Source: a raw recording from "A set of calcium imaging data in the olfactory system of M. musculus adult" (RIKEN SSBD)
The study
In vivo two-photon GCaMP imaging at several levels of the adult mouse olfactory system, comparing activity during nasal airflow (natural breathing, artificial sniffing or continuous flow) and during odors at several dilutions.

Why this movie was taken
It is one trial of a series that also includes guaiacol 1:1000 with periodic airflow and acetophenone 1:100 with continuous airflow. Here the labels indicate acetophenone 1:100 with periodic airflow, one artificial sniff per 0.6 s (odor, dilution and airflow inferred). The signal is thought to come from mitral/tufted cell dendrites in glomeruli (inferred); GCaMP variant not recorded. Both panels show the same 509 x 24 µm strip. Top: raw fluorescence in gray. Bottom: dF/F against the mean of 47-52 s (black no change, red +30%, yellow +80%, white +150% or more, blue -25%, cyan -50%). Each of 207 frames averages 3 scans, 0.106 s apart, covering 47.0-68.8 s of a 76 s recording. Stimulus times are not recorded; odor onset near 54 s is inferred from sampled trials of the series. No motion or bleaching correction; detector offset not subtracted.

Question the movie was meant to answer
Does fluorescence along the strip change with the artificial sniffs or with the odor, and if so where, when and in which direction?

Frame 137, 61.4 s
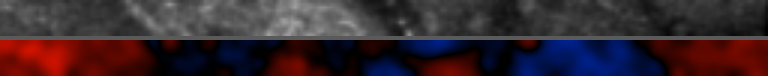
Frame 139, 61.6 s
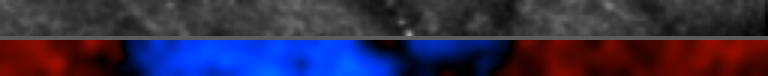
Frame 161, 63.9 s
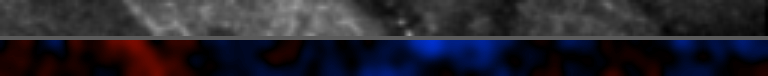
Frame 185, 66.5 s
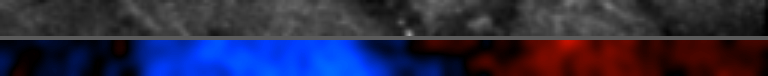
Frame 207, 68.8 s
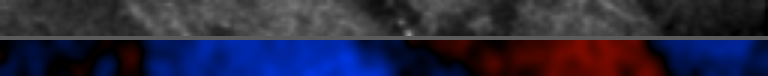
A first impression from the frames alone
Clean-sniff bursts stay enlarged after acetophenone. Seen: zone highs at 63.2, 64.4, 65.0 and 65.6 s are stronger than at any sampled clean-air high before odor, while the low at 66.5 s resembles earlier lows. Notes measure peaks of about 30-35% against 20% before, replicated in a second acetophenone trial and opposite in guaiacol trials. Inference: either short-term potentiation of airflow-driven input or reduced inhibition, or leftover odor in the airway adding a little drive to each sniff. Residual odor is the simplest rival and would also explain the odor dependence.

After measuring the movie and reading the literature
Bigger clean-air responses after one odor
In both trials with acetophenone, one patch of a mouse's smell center responded about 25-30% more strongly to pulses of clean air for at least five seconds after the odor, which it did not do in two trials with guaiacol, and leftover acetophenone is the likeliest cause.

What cannot be tested comes first: there are no odor-free blanks, vapor trace or matched dilutions, so the cause stays open.

In this strip a broad zone, probably one large glomerulus filled with mitral/tufted dendrites, brightens with each artificial sniff of clean air. The first reader noticed larger sniff responses after acetophenone. That is confirmed in 2 of 2 acetophenone periodic trials and 0 of 2 guaiacol trials. The sniff-locked amplitude rose from 0.342 to 0.43 of baseline in the main trial and from 0.322 to 0.41-0.42 in the other. Halves of the pre-odor baseline differ by under 5%. Peaks rose while troughs stayed near 0.6.

Each frame averages three scans, 0.106 s apart. This blunts peaks but treats every trial alike, and rhythm fits agree with block maxima, so averaging is unlikely to have produced the effect. The picture is a smoothed excerpt ending at 68.8 s, so the duration is unknown beyond that. Shift is at most 0.25 display pixel. Detector offset affects percentages of baseline but not the before/after gain.

Right after odor the zone is suppressed in 6 of 6 trials. After acetophenone the sniff response overshoots by about 62.4 s and stays nearly flat. After guaiacol it only climbs back (gain 0.96-0.98 by the end). So guaiacol shows recovery without overshoot, not a true opposite.

Both odors drive the zone about equally (0.74-0.76), so its own excitation does not set the aftereffect. Acetophenone was used at 1:100 and guaiacol at 1:1000, and order differs. Leftover acetophenone, my best explanation at about 57%, would add to each air pulse. The late response equals the clean response plus 20-24% of the step toward the odor response. Relative to the right zone, its timing moves toward the odor timing by 10-16 degrees after acetophenone, against 2-8 after guaiacol, and its excess over guaiacol falls slowly from about 0.14 to 0.10-0.115.

Against that, left and far zone signals return to near baseline while the gain remains, and under continuous flow the zone shows no tonic excess (2 of 2 trials). A short-lived neural gain change therefore keeps about 28%. The right zone grew in one acetophenone trial but not the other, so delivery or state differences remain possible.

The nearest paper opened, PMC13066794, already reports long odor-specific activity after odor in mouse glomerular dendrites, mainly suppression of odor-activated glomeruli. Enlarged clean-sniff responses were not in the passages read; the likely source, Iwata et al. 2017, could not be opened. Two trials in one field do not establish plasticity.

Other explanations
1. Short-lived gain change in bulb or sensory neurons (potentiation, reduced inhibition), about 28%. For: appears with pulses, no tonic excess in 2 of 2 continuous-flow trials; outlasts the left and far zone responses. Against: both odors drive the zone to about the same sniff amplitude (0.74-0.76), so its own drive does not set the gain, though neighbours differ; phase moves toward the odor phase and the excess declines slowly, as residue predicts. No direct test.
2. Changed airflow, valve state, trial order or arousal, about 13%. For: odor, dilution and order are confounded; the right zone also grew in 147 (0.272 to 0.386). Against: right zone unchanged in 148 (0.265 to 0.275) and left and mid zones did not grow.
3. Motion, focus, saturation or sampling alias, about 2%. For: no motion correction and about 5.7 samples per sniff. Against: shift at most 0.25 display pixel, unsaturated outside odor, whole zone affected, harmonic fits agree with block maxima, absent in guaiacol trials processed the same way.

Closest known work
Nearest opened: PMC13066794 (passages): mouse M/T glomerular dendrite imaging including acetophenone; odor-specific post-odor activity lasts 10-55 s and is mostly inverted (odor-activated glomeruli suppressed). Same: signal source, odor, long odor-specific aftereffect, initial suppression. What is left as new: larger responses to clean artificial sniffs in an odor-activated zone, seen in 2 trials of one field.
Patterson et al. 2013 PNAS (reference 23 there, not opened): odor afterimage in the bulb; known here only from that citing text.
PMC4585128 (passages opened): 30 s odor reduces later glomerular odor responses; opposite direction, tested with odor.
PMC5719977 (one passage opened): history-dependent mitral responses on odor backgrounds; no clean-air gain there.
PMC13116878 (passages opened): glomerular activity depends on airflow and summarises Iwata 2017; no post-odor gain found.
PMC7378796 (passages opened): sniff locking, cites Iwata 2017; no post-odor enlargement in the passages.
PMC4672005 (passages opened): adaptation and intensity; only olfactometer methods returned.

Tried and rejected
Motion (at most 0.25 display pixel); saturation (none before or after odor); peak aliasing (harmonic fits agree with block maxima); slow pre-odor trend (baseline halves gain 0.955-1.023); a general airflow increase (right zone unchanged in 148, but it grew in 147). My first view that phase says nothing about residue was withdrawn after the right-zone comparison. First registration script failed. Last literature search refused, quota used.

